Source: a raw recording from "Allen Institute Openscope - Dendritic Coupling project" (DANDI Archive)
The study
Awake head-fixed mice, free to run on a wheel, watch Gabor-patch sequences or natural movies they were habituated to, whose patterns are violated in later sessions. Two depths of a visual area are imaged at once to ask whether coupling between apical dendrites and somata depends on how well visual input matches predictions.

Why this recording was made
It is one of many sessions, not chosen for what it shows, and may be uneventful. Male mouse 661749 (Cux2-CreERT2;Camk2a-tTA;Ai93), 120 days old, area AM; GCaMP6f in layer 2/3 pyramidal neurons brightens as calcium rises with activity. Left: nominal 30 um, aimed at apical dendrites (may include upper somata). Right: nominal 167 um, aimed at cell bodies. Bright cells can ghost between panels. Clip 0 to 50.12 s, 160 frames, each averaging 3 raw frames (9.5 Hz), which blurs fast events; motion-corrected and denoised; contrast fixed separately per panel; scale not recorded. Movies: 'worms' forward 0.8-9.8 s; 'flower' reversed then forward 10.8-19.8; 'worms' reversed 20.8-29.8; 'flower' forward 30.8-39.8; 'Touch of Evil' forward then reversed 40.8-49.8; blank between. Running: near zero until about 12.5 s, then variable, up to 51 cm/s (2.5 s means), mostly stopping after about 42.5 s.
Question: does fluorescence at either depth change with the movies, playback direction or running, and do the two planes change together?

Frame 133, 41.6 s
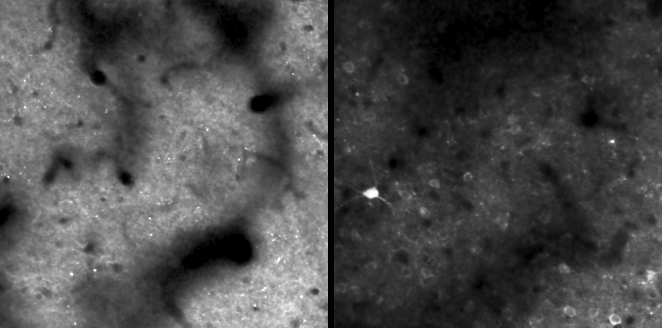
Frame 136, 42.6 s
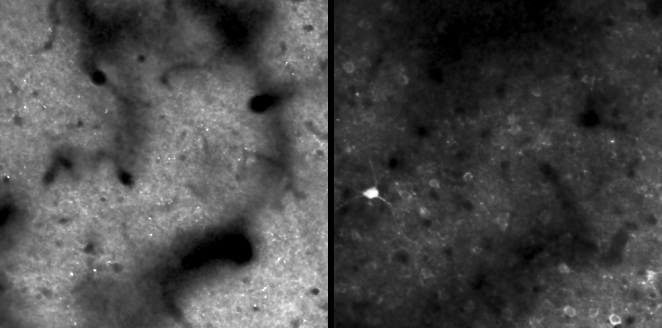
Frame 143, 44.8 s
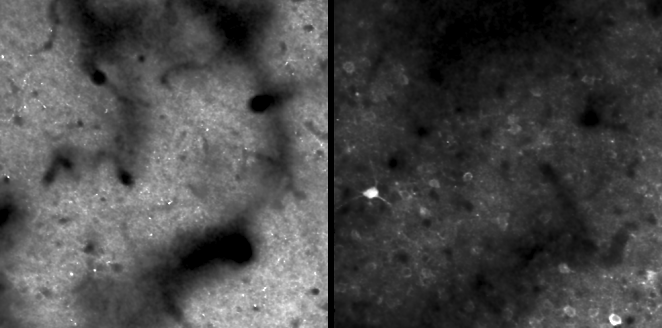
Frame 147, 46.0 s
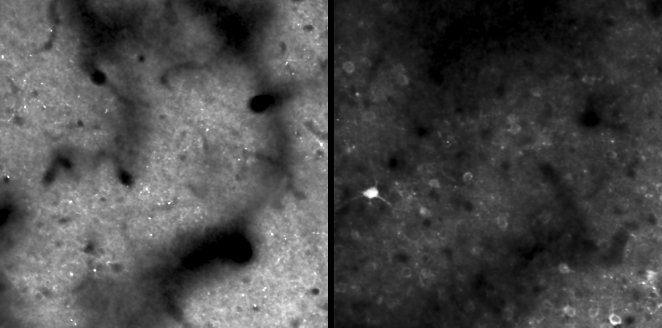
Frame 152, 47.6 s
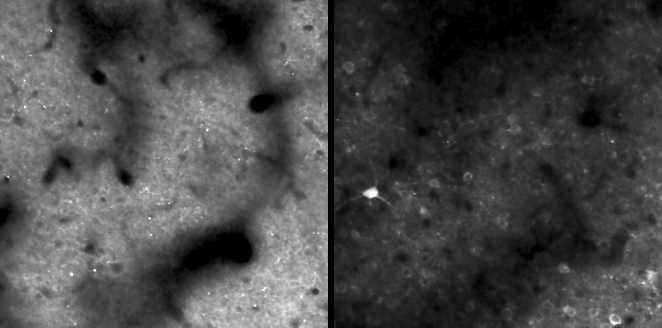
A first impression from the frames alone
Deep soma and overlying superficial branches brighten together at 43.5 s. The soma fills from 43.2 to 43.5 s and regains its dark nucleus by 44.4 to 44.8 s. A small branched superficial spot above it follows the same onset but fades sooner, with a second punctum about one soma width away. This is the only candidate dendrite-soma pair in the clip. The smaller size, offset and faster decay argue against simple panel crosstalk, although a thresholded weak ghost of a saturated soma could also look smaller and briefer. Back-propagating spikes into the tuft, or a tuft event helping drive the burst, would both fit. No trunk is traced, and order is unresolved at 0.3 s per frame. The same soma's smaller event at 19.2 s has no noted superficial partner, which could reflect event size or weaken the pairing.

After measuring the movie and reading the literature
Deep cell and overlying dendrite spots brighten together
In the one large burst of a deep nerve cell in this clip, two tiny spots near the brain surface almost directly above it lit up at the same moment, probably twigs of that cell's own dendrite rather than optical leakage, although the connecting branch was not traced.

What cannot be shown comes first: no trunk was traced between the planes, only one large event exists in this clip, and raw unclipped data were not available. The claim is about one cell and one event.

The first reader's coincidence is real. A deep soma begins to rise in frame 138, is mostly clipped in 139-140, and then decays. A 27-pixel superficial spot at its lower-left edge and a punctum about 28 pixels away rise with it, far above their own fluctuations. With the soma's unclipped rim as template, these are two of two matching places in the superficial plane at strict thresholds; looser thresholds add up to six distant ones.

Optical leakage is the main alternative. The same cell, re-found in two of two sibling movies by its surroundings, does leak there, as a complete soma-shaped copy at about 15%. In this clip leakage is 3-4% over the soma and 0-2% for four other deep transients. The soma outline away from the spot barely brightens, and the punctum has almost nothing beneath it. Leakage reshaped by denoising may still contribute to the spot; it does not explain the punctum.

Processing matters. Averaging three frames cannot create a localised spot, but with denoising it blurs timing. The fixed display ceiling makes the soma seem to decay slowly, so 'fades sooner' fails on unclipped pixels, though a censored fit still gives a somewhat faster spot.

Evidence against pairing: the 19.2 s event has no partner, making one of two measurable events. A proportional partner would be about the size of the noise, so this is a weak test. A template from the clipped soma found neither place. In sibling movies, non-ghost puncta accompany this cell's large event cleanly in one of two; in the other the deep plane lights at the same places.

The likeliest reading is the cell's own apical dendrites invaded during a burst (about 70%, inferred). Another neuron's dendrites remain possible. The superficial spots reach more of their peak in the first frame, but so do thin processes in a sibling movie, including one in the deep plane, so a tuft-first order is untested.

No paper on this dataset was found; the team's earlier paper did not record both compartments in the same neurons. The nearest paper opened shows layer 2/3 dendritic transients mostly coinciding with global events in motor cortex, and layer 5 work shows small somatic events fading before the tuft. What is left is one ordinary likely example in area AM.

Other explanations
(1) Crosstalk of the soma, reshaped by denoising, as the source of the spot: about 0.12. FOR: the spot overlaps the soma; the same cell ghosts at about 15% in both sibling movies; a neighbouring soma there ghosts unevenly (310 bright edge, 98 top); unclipped spot and soma waveforms are alike. AGAINST: the same cell's ghosts fill its outline at the same pixels (spatial r 0.96 and 0.74, here 0.16); it cannot make the punctum. (2) Another neuron's co-active dendrites: about 0.15. FOR: no trunk; one event. AGAINST: 2 of 2 strict matches lie beside this soma. (3) Tuft event first, driving the burst: about 0.03. FOR: at frame 138 spot 0.34 and punctum 0.52 of peak, soma 0.12, trunk 0.15. AGAINST: smaller on unclipped pixels (0.15-0.33 against 0.07); thin processes also lead in rec_15985294, including one in the deep plane (0.63-0.86 against 0.46); clipping, denoising and 0.3 s frames prevent ordering. (4) Focus shift as running stopped: about 0.02; image correlation unchanged.

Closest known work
Nearest: PMC6821494 (opened, passages): layer 2/3 dendrites imaged with their soma in motor cortex; most dendritic transients coincide with global events. Same: layer 2/3 dendrite and soma light together. Differs: traced dendrites, many events, another area. PMC6974354 (opened, passages): layer 5 V1; nearly all tuft events are seen in the soma, about 40% of somatic events, mainly small, fade before the tuft. Differs: layer 5, identified cells. PMC8979587 (opened, beginning): back-propagating spikes evoke calcium in some layer 2/3 apical branches and not sisters; whole-cell recordings of single cells. PMC10860604 (opened, passages): same project, different neurons at each depth. PMC10192216 (abstract only): its dataset. Left as new: only one further likely example, in area AM with paired planes; no new principle.

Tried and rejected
Ghost with a fixed panel shift: best r 0.58 at (-3,+5), on the edge of the search window, uninformative. Whole-plane alignment peaks broadly at (0,-3), r 0.17. Clipped-soma template: no near match in this clip or rec_15985294, because clipping lengthens the soma waveform; the unclipped rim template finds both here. Spot-derived template: circular for the spot. Scaling at 19.2 s: underpowered. Event at 46.7 s: baseline contaminated. Stimulus or running as cause: one event, not testable.

